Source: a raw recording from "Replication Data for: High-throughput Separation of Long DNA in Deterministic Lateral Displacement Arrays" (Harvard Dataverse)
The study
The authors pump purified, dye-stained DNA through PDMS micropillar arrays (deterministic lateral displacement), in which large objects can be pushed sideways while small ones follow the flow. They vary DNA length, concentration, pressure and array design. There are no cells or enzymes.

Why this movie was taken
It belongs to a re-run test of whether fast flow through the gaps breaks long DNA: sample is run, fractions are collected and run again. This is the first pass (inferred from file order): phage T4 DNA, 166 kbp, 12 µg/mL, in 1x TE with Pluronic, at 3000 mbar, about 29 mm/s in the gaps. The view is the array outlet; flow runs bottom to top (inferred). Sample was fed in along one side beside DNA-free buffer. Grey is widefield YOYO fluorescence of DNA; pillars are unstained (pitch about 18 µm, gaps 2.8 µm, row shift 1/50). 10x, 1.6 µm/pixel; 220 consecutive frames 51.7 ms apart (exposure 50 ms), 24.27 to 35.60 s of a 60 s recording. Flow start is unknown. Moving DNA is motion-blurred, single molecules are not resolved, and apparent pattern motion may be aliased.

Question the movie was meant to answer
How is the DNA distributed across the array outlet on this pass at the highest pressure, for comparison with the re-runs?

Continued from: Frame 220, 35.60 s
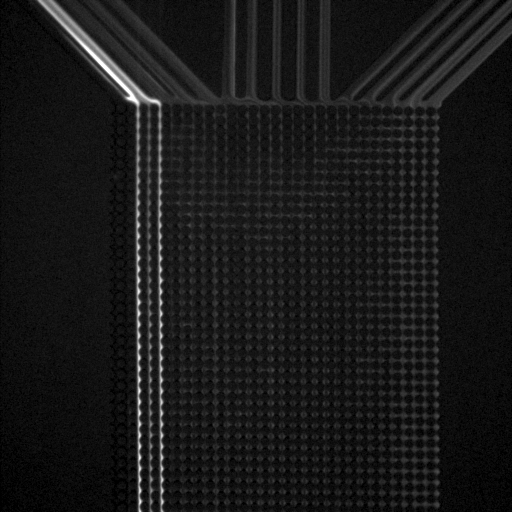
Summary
Long T4 coils are bumped sideways by tilted pillar rows, while smaller or undisplaced DNA follows the flow on average. Already at 24.27 s, most conspicuous YOYO signal lay in two narrow streams near one wall, with a weaker lane between them and nearly DNA-free lanes outside. The streams kept these positions to 35.60 s although the DNA was replaced continually: richer and leaner portions moved along the lanes toward the outlet at roughly 13–17 mm/s, crossing the view in about one frame. Lane positions were steady, but load was not. The middle lane nearly emptied and refilled many times, lowest at 29.29 s, and then carried about a quarter more signal in the last third of the recording while the inner stream eased. This points to changes upstream, either uneven supply or DNA bumped one lane more or less. Where the outer stream turned into its outlet, a hook repeatedly grew, was drawn into a strand and shrank, most strikingly at 26.34 and 34.25 s. Dilute DNA filled the remaining lanes, rising toward the opposite wall, without general gain. At that wall's exit corner, the outflow switched state within one frame after 30.37 s.

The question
Partly answered. From 24.27 to 35.60 s, the DNA is distributed consistently: two concentrated streams and a variable middle lane enter the outlet on one side, while weak DNA spreads across the remaining lanes and reaches the central and opposite outlets. This is a usable baseline, best averaged over time because lane shares fluctuate. The two re-run recordings lack the twin streams: in 2.1 DNA lies mainly mid-array, and in 2.2 mainly beside the opposite wall. Because concentration was halved and the fraction fed into each is not stated, that contrast does not by itself show breakage. The movie does not give collected amounts: dilute DNA covers many lanes and could add up to a substantial fraction, and brightness must be weighted by flow. The weak DNA could be fragments, undisplaced T4 or mixed feed, and its lack of gain cannot exclude constant breakage upstream.

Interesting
1. Displaced DNA favours two lanes and underfills the one between them, with abrupt changes (30.53–30.79, 34.93–35.19 s). Individual episodes look like exchanges, but over the whole recording frame-to-frame changes in the three lanes are essentially uncorrelated, so a simple swap is not the rule. Interacting coils may deflect one another upstream. The pattern is certain, the cause uncertain. Test: image upstream at lower concentrations, with a monitored feed.

2. The exit hook recurs whatever its lane carries: strand strength in the outlet is unrelated to the outer lane's signal. Links re-form mainly in one zone before the outlet, and flickering links also occur in both re-runs. Elastic stress in stretched DNA could drive both; waves and vortices are known in pillar arrays, but for λ DNA at 400 µg/mL (PMC10603618). Confidence is moderate for unsteady flow at the hook, low for elasticity and for the links, which may be aliased. Test: high-speed imaging with tracer beads, varying pressure, DNA length and viscosity.

3. At the opposite wall's exit corner, a DNA patch present from the start vanishes between 30.37 and 30.43 s, and the outermost outlet strand fills in the same step and stays filled. A brief patch beside the central divider begins at 30.37 s. Trapped DNA may have washed out, or flow may have switched states; central-outlet strands also switch, near 28.51, 31.31 and 33.32 s. The change is clear, its cause unknown. Test: long recordings of that corner with beads, with and without DNA.

